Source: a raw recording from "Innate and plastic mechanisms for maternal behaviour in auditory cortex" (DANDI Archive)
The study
Mouse pups away from the nest emit ultrasonic distress calls, and virgin females can learn to retrieve them while co-housed with a mother and litter. The authors imaged calcium in excitatory or inhibitory neurons of the auditory cortex of female mice during tones, recorded pup calls and calls morphed faster or slower, to ask how much call sensitivity is innate and how experience and oxytocin shape it.

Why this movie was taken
Mouse NV120 (C57BL/6) is a pup-naive virgin never co-housed with pups, a control for hearing calls under the microscope on three consecutive days; this is day 1. In vivo two-photon imaging, excitatory neurons; a cell brightens as calcium rises with firing. The indicator is not named. The session label lists calls j1a (non-prototypical), j5b and j6b (prototypical, with the most common interval between syllables). Sound times are not stored. One grey panel, raw frames 961-1194 of 1220, about 0.26 s apart, clip time 0 to 58.11 s. A 7-frame (1.8 s) running mean and spatial smoothing blur fast events; fine flicker is photon noise. Fixed contrast; no motion or bleaching correction; scale not recorded; view may be rotated or mirrored.

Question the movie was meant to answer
Do excitatory neurons in a pup-naive female change brightness while pup calls are played, and if so which cells, and when?

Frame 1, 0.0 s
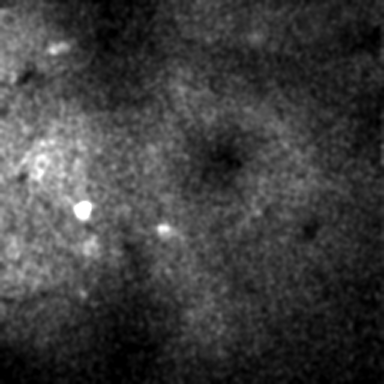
Excitatory neurons of the auditory cortex pass processed sound to each other and to other brain areas, while local inhibitory cells limit when they fire. When such a neuron spikes, calcium enters through voltage-gated channels and binds the indicator, so its soma brightens quickly and then fades over a second or more as calcium is pumped out. This female has never lived with pups, so the recording tests whether her cortex responds to calls before maternal experience could have tuned it.

At this moment most labelled neurons are probably near resting calcium, since few somata stand out from a hazy neuropil of dendrites and axons. One cell shows a bright rim around a dim centre, as expected of an indicator kept out of the nucleus. Near it, a compact body is evenly filled and saturated, and a smaller bright one lies further off. These could be firing, but the filled one could equally be an overexpressing or unhealthy cell with indicator in its nucleus; one frame cannot separate these. Dark patches are probably blood vessels or their shadows, and the uneven haze probably reflects differences in labelling or depth. Only a rise and decay against each cell's own baseline will reveal activity, and without sound times it cannot be tied to a call.

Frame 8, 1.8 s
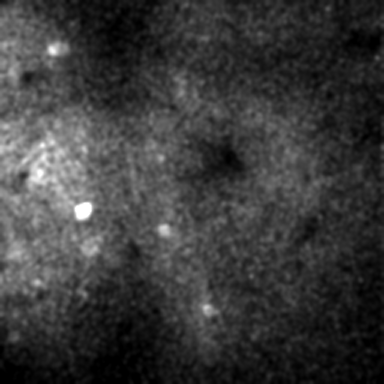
A small neuron, or part of one, in the dim tissue beyond the labelling gap probably takes in calcium during a short burst of spikes. It is nearly lost in the neuropil at first, roughly doubles its signal by 1.3 s and stays bright to 1.8 s; decay has not yet followed. A cell entering the focal plane could look similar, but nothing else in the field sharpens or blurs with it.

Meanwhile the smaller bright body across the gap from the round soma loses about half of its excess signal without moving, as expected if calcium is being cleared after firing that began before the clip.

The saturated cell is probably just past its own peak. Its clipped area grows until about 0.5 s and has begun to shrink by 1.8 s, although clipping hides the height of that peak. A thin process reaching it supports a labelled neuron.

The rimmed profile changes outline and the small dark patches change shape, but no more than photon noise would make them, so these changes report neither calcium nor tissue movement. Most somata show no clear transient.

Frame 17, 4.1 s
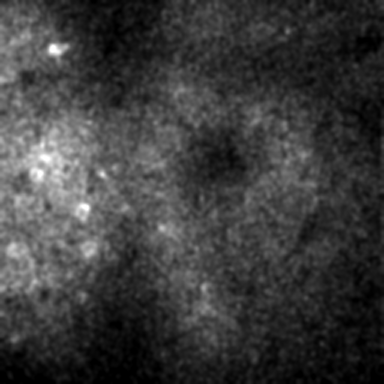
The cell that had been saturated loses much of its signal, as expected when calcium is cleared after a burst of spikes. Its clipped core shrinks from 1.8 s onward, is small by 3.1 s, and by 4.1 s the cell is a bright rim around a darker centre. That rim argues against indicator filling the nucleus; clipping probably hid an excluded nucleus. The neuropil around it does not dim with it, and the nearby rimmed profile keeps its place, so the loss belongs to this cell.

A compact body in the separate labelled patch does the opposite. It brightens from about 1.8 s, peaks near 3.1 s at over 40% above its resting level and has started to decay by 4.1 s, a rise and fall that suits spike-driven calcium entry followed by clearance.

The small structure beyond the gap has lost most of its signal by 2.6 s, completing a transient of about two seconds, and the compact structure across the gap returns to its resting level by 4.1 s. A small spot beside the rimmed profile appears by 4.1 s and may be another onset. These cells rise and fall at different moments, so no single movement or shared volley explains them.

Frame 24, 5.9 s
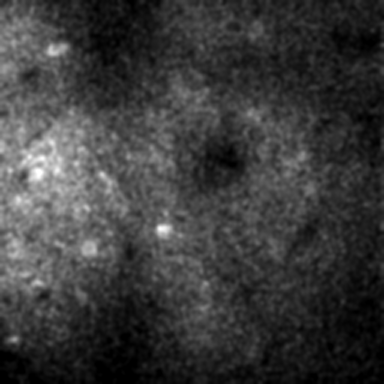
Several excitatory neurons or their processes take in calcium within about a second, a loose cluster of firing scattered over the field. A thin neurite beside the rimmed profile roughly doubles in brightness, peaking near 5.1 s; a small structure in the neuropil beyond the labelling gap more than doubles at the same moment; and a third, in the dim tissue at the edge of the field, reaches its peak at about 5.6 s. All three are already falling by 5.9 s. The neurite's brief rise and decay fit calcium spreading through a dendrite or axon during firing.

The compact structure across the gap follows slightly later. It is still near rest at about 4.9 s and is some 60% above it by 5.9 s, an onset that the running mean will have slowed.

The cell that had been saturated keeps losing signal. Its rim survives to about 5.4 s and has nearly merged with the neuropil by 5.9 s, probably because its calcium is nearly back to rest.

The surrounding neuropil brightens by only a few percent near 5 s. Shared input could link these cells, but without sound times it cannot be called a response to a call.

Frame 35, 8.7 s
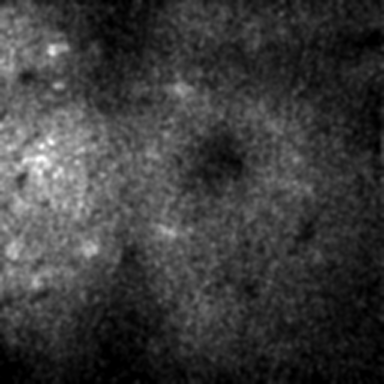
The compact structure across the labelling gap rises briefly to a peak near 6.4 s and then clears its calcium in place. It has lost most of its excess signal by 7.4 s and is close to rest by 8.7 s, while the round soma beside the gap keeps its brightness. The faint oblique outline that remains is probably its resting shape, so a rise of about one second and a decay of about one to two seconds make this a good candidate for a short burst.

As it fades, other cells probably begin to fire. A small spot in the separate labelled patch and a faint body lying in the labelling gap both brighten from about 7 s and peak at about 8 to 8.4 s. A weaker spot appears near the large dark area at the same time, barely above photon noise. All three are starting to dim by 8.7 s. The labelled neuropil rises by several percent around 7.9 s, which suggests input shared across the tissue and not just isolated spikes.

The rimmed profile and the thin process beside it show nothing beyond noise once the neurite's own signal has decayed. No call response can be assigned.

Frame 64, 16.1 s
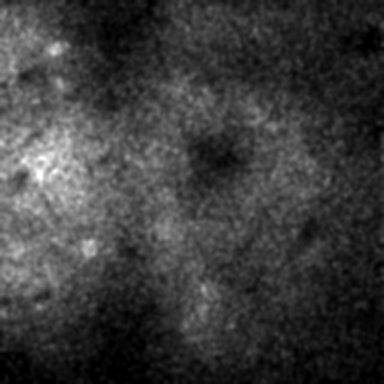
One small neuron, or part of one, in the separate labelled patch probably fires twice over these seven seconds. Its spot falls back to rest by 9.7 s, brightens to about 85% above rest at 11.5 s, is back near rest by 13.6 s, and rises again to a peak near 15.9 s. Each rise and fall takes about three seconds and returns to the same place, as expected of brief bursts followed by calcium clearance.

Near the end of the interval a second onset begins. A small elongated spot in the neuropil beyond the labelling gap starts to brighten at about 15 s and is some 70% above rest at 16.1 s, still rising, so calcium is probably entering there.

The rest of the labelled cells stay quiet. The compact structure across the gap remains near rest, the round soma beside the gap and the compact body in the separate patch hold steady, and the rimmed profile's changing outline is no larger than photon noise. The neuropil dips slightly near 13 s and recovers by 16 s. Sparse firing by a few cells amid many silent ones is the simplest reading, and its relation to the calls is unknown.

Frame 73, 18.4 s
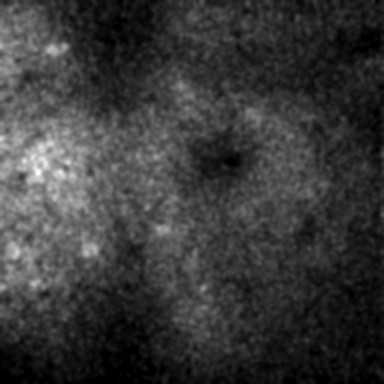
The small neuron or neurite in the neuropil beyond the labelling gap completes the clearest calcium transient of this interval. It continues to brighten from 16.1 s, peaks near 16.9 s at more than twice its resting signal, and has lost about half of that rise by 18.4 s. Only this spot rises so strongly, while the surrounding neuropil changes by a few percent, so local calcium entry during firing and subsequent clearance explain it better than a change of focus.

The spot in the separate patch finishes clearing its own calcium, losing most of its signal by 16.9 s and reaching rest by 18.4 s. Its peak came before that of the structure beyond the gap, so the two probably did not share one sudden input.

The compact structure across the gap gathers into a faint spot around 17 s, but this rise is too small to separate from photon noise. The rimmed profile, the round soma and the vascular shadows likewise show no reliable change, and the neuropil as a whole is slightly below its usual level by 18.4 s. Most labelled cells are therefore near rest as the interval ends.

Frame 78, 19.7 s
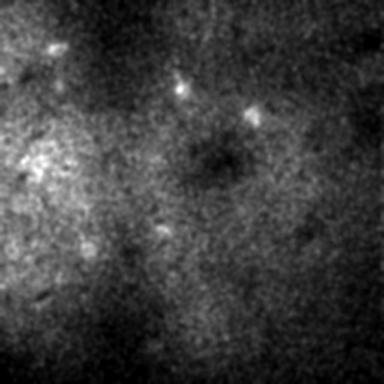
At least three excitatory neurons, or parts of them, begin taking in calcium together, the clearest shared onset so far. Two lie beside the large, probably vascular dark area: both are faint at 18.4 s and about double by 19.7 s, one a compact body with a short tapering process, the other wedge-shaped. The small spot in the separate patch rises with them, as does a faint body in the labelling gap. Since the running mean spreads a sudden jump into a ramp, the true onsets could be abrupt and nearly simultaneous.

The labelled neuropil brightens over the same second, by roughly 5 to 8% across well-separated regions. In other cortex such neuropil signals pool the activity of many axons and dendrites and are coherent over wide areas [PMC5519560], so a volley of input shared by many cells probably drives this moment. Sound could supply it, but so could spontaneous cortical activity.

Not every cell joins in: the round soma beside the labelling gap hardly changes. Sideways drift is well below a cell's width, and the rimmed profile changes only within photon noise, which makes a focus shift an unlikely cause. Decay in place has still to be seen, and a link to a call stays untestable.

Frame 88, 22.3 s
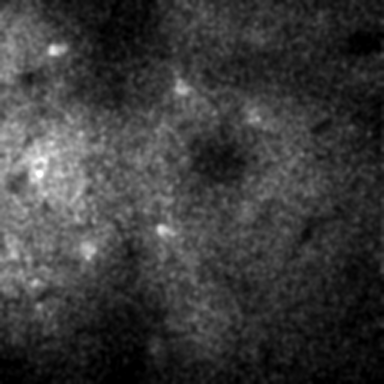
The neurons that fired together now clear their calcium in place, completing the first strongly synchronized event of the clip. The tapering and wedge-shaped cells peak at about 20.7 s, near two and a half times their resting signal, and the spot in the separate patch and the faint body in the labelling gap peak within about 0.3 s of them. The wedge-shaped cell and the separate-patch spot have lost most of their rise by 22.3 s; the tapering cell and gap body fade somewhat more slowly.

The labelled neuropil follows the same course. It reaches about 7% above its usual level near 20.4 s and is back by 22.3 s, so many dendrites and axons outside the bright cells probably took part. Such coincident rises are far more than these cells' timing would give by chance, which favours shared input.

The compact structure across the gap keeps different time. It is near rest while the others peak and begins to brighten from about 21.2 s as they decay, so it is probably driven separately. The rimmed profile and the vascular shadows stay within photon noise, giving no sign of the excursion in depth that would otherwise be the main rival. Whether a call triggered the volley cannot be known.

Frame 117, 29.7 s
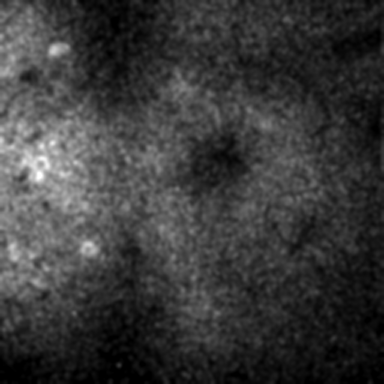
The compact structure across the labelling gap probably fires alone here, just after the synchronized cells. It peaks near 22.8 s at almost 60% above rest, loses more than half of that by 24.6 s, and sinks slowly back to rest by 29.7 s. The fast fall suits calcium clearance; the slow tail may include some weaker firing around 26 to 27 s, but this is within photon noise. It keeps its place as it dims, and its vaguer outline is what a small body near resting calcium should look like.

The cells that fired together complete their decay. The wedge-shaped body is near rest by 23.6 s, and the tapering cell reaches rest by about 25 s; its thin process stays faintly visible after the body fades, probably because the process contains enough resting indicator to be seen.

The round soma and a pale neighbour brighten slightly near 27 s, too weakly to call firing. The neuropil stays flat and a little below its usual level through most of the interval, so after the earlier volley the labelled network is mostly quiet. Nothing here requires movement through the focal plane.

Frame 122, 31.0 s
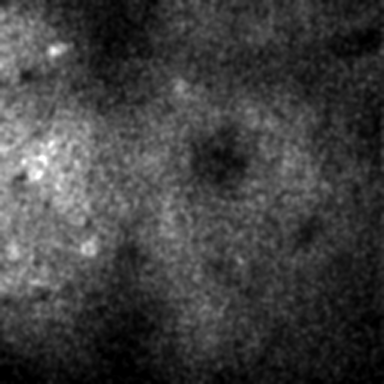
The labelled neuropil brightens across the field, probably because many dendrites and axons take in calcium together. From near or slightly below its usual level at 29.7 s it climbs to about 6 to 9% above it by 31.0 s in the well-labelled tissue, and proportionally more in dim tissue far away, while the dark area around the large vessel brightens far less in absolute terms. That distribution suits shared synaptic input better than stray light. A change of brightness caused by movement cannot be wholly excluded, since the tissue slips sideways a little, but by well under a tenth of a cell's width.

No separate cell shows a clear transient yet. The compact structure across the gap stays near rest, and the weak spots near it and by the large dark area are no stronger than photon noise allows. The body beneath the rimmed profile is slightly brighter, but it lies in dense neuropil that is rising too. The round soma and the compact body in the separate patch are steady.

A network-wide rise without obvious somatic firing may reflect input that leaves most of these cells below spike threshold, or firing too weak to see. A call could be the source, but no sound time is available.

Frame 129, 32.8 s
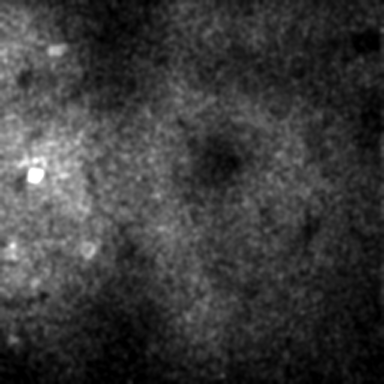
A body touching the rimmed profile probably takes in calcium during a burst of spikes, the strongest and most local onset so far. It begins to fill after 31.0 s, is largely saturated by 31.5 s and stays so to 32.8 s. A sudden jump smeared by the running mean would give such a ramp, and clipping hides the peak and any unlabelled nucleus.

Its onset coincides with the crest of the field-wide neuropil rise, at about 31.2 s. The neuropil then falls to slightly below its usual level by 32.8 s while the body remains saturated, so the cell's signal is not merely a share of the surrounding haze. A volley reaching much of the network may have brought this one neuron to fire strongly. A small structure in the dim tissue at the edge of the field also brightens from about 31.5 s and peaks near 32.3 s, so it probably fires as well.

The rimmed profile beside the body and the round soma's ring stay in place, and a sideways slip of about a tenth of a cell's width is far too small to create the new bright area. A decay in place would strengthen the case, but one unclocked event cannot be called a call response.

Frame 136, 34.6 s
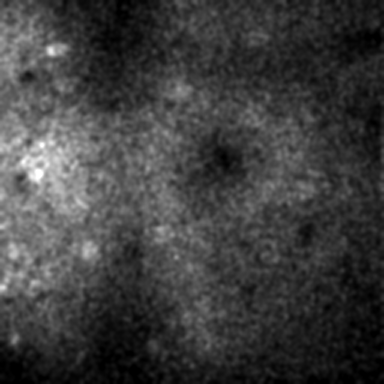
The body touching the rimmed profile is losing signal in place, the decay expected after its probable spike burst. It stays largely saturated to 33.0 s, shrinks quickly through 33.3 to 33.8 s, then fades more slowly to a small bright core by 34.6 s. A plateau of about 1.5 s followed by this decay suits clipped calcium being cleared, and makes firing here one of the firmest cases so far. The rimmed profile and the round soma vary only as much as photon noise would make them, so there is no need to invoke a shift of focus to hasten the fall.

As that cell recovers, the network probably begins another episode. The labelled neuropil, low at about 33 s, climbs to around 4 to 6% above its usual level by 34.6 s across well-separated regions. The small structure at the dim edge of the field dips and brightens again, and the faint body in the labelling gap is rising by 34.6 s. The compact structure across the gap is still near rest. Renewed shared input could start all of these, and whether that input came from a call is untestable.

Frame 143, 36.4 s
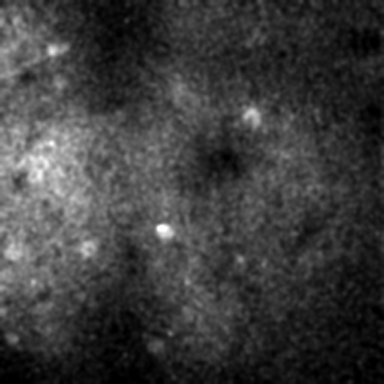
Two well-separated excitatory neurons, or parts of them, take in calcium almost together, on top of a broader rise in the network. The compact structure across the labelling gap is near rest at 34.6 s, is half-way up by about 35.1 s, begins to saturate by 35.8 s and is brightest at 36.4 s. The cell at the edge of the large dark area keeps the same time and becomes a bright arc, as expected of cytoplasm around an unlabelled nucleus. It sits exactly where the wedge-shaped cell brightened near 20.7 s, so this is probably one neuron firing a second time.

Other cells contribute around them. The faint body in the labelling gap peaks near 35.8 s, having also peaked with the wedge-shaped cell before; the small structure at the dim edge peaks near 35.1 s, and the spot in the separate patch shows a weaker rise near 36.1 s. The neuropil stays raised to about 36 s. Shared input probably links them, though the tapering cell, the wedge's earlier partner, does not join.

The body touching the rimmed profile keeps fading, consistent with continued clearance. The round soma is steady, which argues against a change of focus. No sound time ties the episode to a call.

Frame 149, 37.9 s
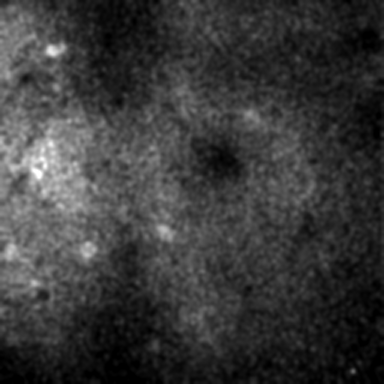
The two neurons, or parts of them, that brightened together now lose signal in place, as expected if calcium is being cleared after a shared burst. The compact structure across the labelling gap is still saturated at about 36.9 s, has left saturation by 37.4 s and is only about a quarter above rest at 37.9 s. The wedge-shaped cell at the edge of the large dark area falls over the same period to about a third of its peak rise. Their matching rise and decay, and the steady round soma between them and the edge of the labelled tissue, favour real calcium clearance in both.

The rest of the episode dies away with them. The faint body in the labelling gap and the small structure at the dim edge lose much of their signal, and the labelled neuropil drops to slightly below its usual level by 37.9 s. The network therefore returns toward rest together, about two seconds after its peak.

The rimmed profile and the body touching it look sharper by 37.9 s, but this lies within photon noise and is not evidence of renewed firing. Without sound times, the episode cannot be linked to a call.

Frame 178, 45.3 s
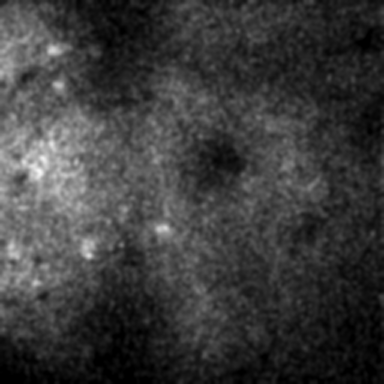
The compact structure across the labelling gap probably fires again, more weakly than in its last burst. After a low shoulder to about 39.4 s it is nearly at rest by 41.5 s, rises from about 42.5 s, peaks near 44.0 s at a little over half above rest and is clearly falling by 45.3 s. Rise and decay take about as long as before, so a smaller burst explains it better than a slow build-up.

The spot in the separate patch begins a new transient as that one fades. It is at rest at 44.0 s and about 90% above it by 45.3 s, still rising, in the same place as its earlier events. No decay is visible yet, but the strong local onset suits calcium entry during firing. The two structures are out of step, so they probably do not share their input here.

Most other cells are quiet. The wedge-shaped and tapering cells stay near rest, the body touching the rimmed profile shows no rise above photon noise, and the round soma holds its level. The neuropil has no large excursion, unlike during the earlier clustered events. No change can be tied to a call.

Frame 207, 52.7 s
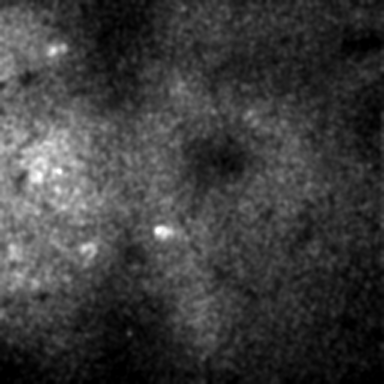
The small neuron, or part of one, in the separate patch probably fires twice here, the second time together with the tapering cell. Its first transient peaks at about 45.6 s, near twice the resting signal, and has mostly decayed by 47.6 s. It rises again from about 48 s to an even higher peak at 49.7 s. The tapering cell, on the far side of the large dark area from the compact structure, brightens over the same second and also peaks at 49.7 s. Both had risen together near 20.5 s, so they may share an input or a connection. The spot clears by 52.7 s, and the tapering cell is close to rest by then.

The compact structure across the gap runs through its own cycle. It finishes clearing and is at rest from about 48 to 51 s, then rises from 51.5 s and is over 80% above rest, and saturating, at 52.7 s. The round soma beside the gap stays visible at similar brightness throughout, so a real calcium rise is likely.

The neuropil shows only weak rises of a percent or two around these events. Different cells therefore take turns, without the field-wide surge seen earlier. The rimmed profile varies only within photon noise, and no change can be tied to a call.

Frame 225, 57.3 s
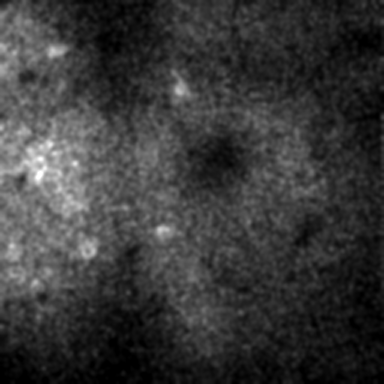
The compact structure across the labelling gap is losing its signal in place, as expected if calcium is cleared after another probable burst. It peaks near 54.0 s at about twice its resting level, its strongest event of the clip so far, keeps a shrinking saturated core to about 55.3 s, then dims steadily to about 30% above rest by 57.3 s. Over the same time the round soma beside the gap keeps its brightness, so a general loss of signal or focus is unlikely to explain the decay. The long bright phase probably means several bursts or sustained firing.

The tapering cell begins another rise as this one ends. It is at rest until about 56.6 s and some 70% above rest by 57.3 s, in the same place and with the same process as near 20.7 and 49.7 s. A repeated local onset in one recognizable neuron is best explained by renewed spike-driven calcium entry, but no decay has followed yet.

The two cells again fire at different times. The rimmed profile, a small spot beside it and the distant vascular shadow show nothing beyond photon noise, and the neuropil falls slightly below its usual level by 57.3 s. Neither change can be tied to a call.

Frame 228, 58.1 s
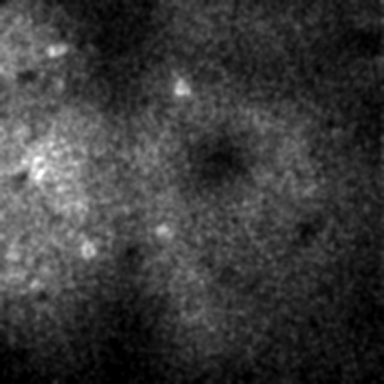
The neuron with the tapering process reaches a high calcium level as the clip ends, probably in its third clear burst. It climbs from 57.3 s to nearly twice its resting signal by about 57.9 s and holds there, its body a compact triangle in the place it occupied in earlier events. Its process does not fade beyond photon noise, so there is no reason to think the focal plane is moving. The decay lies outside the clip.

The compact structure across the labelling gap dims only slightly further, the slow tail expected of calcium clearance, while the round soma stays steady.

Over the whole clip, a small set of excitatory cells or processes in this pup-naive female showed repeated transients, some alone and some together. The clearest shared episodes peaked near 20.5 and 36 s, during rises of the neuropil, and a third neuropil rise near 31 s accompanied the burst beside the rimmed profile. Shared input is therefore likely at those moments. Without sound times, though, none can be called a response to pup calls.

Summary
Excitatory neurons of the auditory cortex signal by spiking. Each burst lets calcium in through voltage-gated channels, and the indicator brightens until the calcium is cleared. In this pup-naive female a small set of cells or processes fired repeatedly in fixed places, while most somata showed no clear transient. One cell was saturated at 0.0 s, left saturation by 4.6 s and was near rest by about 6 s. The compact structure across the labelling gap was already bright at 0.0 s and peaked again near 6.4, 22.8, 36.4, 44.0 and 54.0 s. A spot in the separate patch peaked near 8.4, 11.5, 15.9, 20.5, 36.1, 45.6 and 49.7 s. The tapering cell peaked near 20.7 and 49.7 s and was bright again at the end; the wedge-shaped cell peaked near 20.7 and 36.4 s. A body touching the rimmed profile saturated from about 31.5 to 33.3 s. Brief single events occurred elsewhere, including a neurite near 5.1 s. The labelled neuropil rose by about 5 to 10% near 20.4, 31.2 and 34.6 s. Sideways drift stayed near or below a tenth of a cell's width, and the rimmed profile and vascular shadows varied no more than photon noise would make them, so there is no good evidence that depth shifts made these transients; a small shift cannot be excluded.

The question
The movie answers it in part. Excitatory cells or processes do change brightness, most probably through firing, and the times above say which and when. Some fire together: the tapering and wedge-shaped cells, the separate-patch spot and a faint body in the gap all peaked within 0.3 s of 20.6 s, and the wedge-shaped cell, compact structure and gap body clustered near 36 s. This synchrony is more than the cells' own timing would give by chance (about 1 in 200 shuffles), and the active cells as a group tended to be bright when the neuropil was, which points to shared input. Whether that input was a pup call is not answered. Sound times are missing, the shared episodes have no clear regular rhythm, and synchronous activity also arises without sound: correlated spontaneous firing is known in mouse auditory cortex [PMC6968873]. The running mean blurs onsets, and weak responses would be lost in photon noise, so lack of a visible response does not show that a cell was insensitive.

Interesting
1. The brightest cell at the start is nearly invisible once it fades, with only two small flickers at its site later, near 11.3 and 41.3 s, that are hard to tell from noise. This suggests sparse firing from a low resting signal. In another recording from the same mouse and day a ring-shaped soma at this place brightens strongly again, so it is probably a healthy neuron and not an overfilled one (high confidence). Longer recordings with silent trials would show what drives it.

2. Cells differ in the company they keep. The tapering cell shares events with the separate-patch spot, the wedge-shaped cell and the gap body share two events, and the compact structure often fires alone. They could form loose subgroups with common input or different sound preferences, or the overlap could be luck in under a minute (moderate confidence in the grouping). Many repeats with logged calls would separate these.

3. The neuropil surges across the field, at 31.2 s with only one strongly active cell nearby. In visual cortex, neuropil signals pool many axons and dendrites and are coherent over wide areas [PMC5519560], so these surges may mark input volleys, whether sound-driven or a change of brain state. Axial shifts of several microns can occur in head-fixed mice [PMC7318612] and alter brightness (low confidence that this is the cause here). Sound times, pupil and locomotion records and a static second marker would tell these apart.

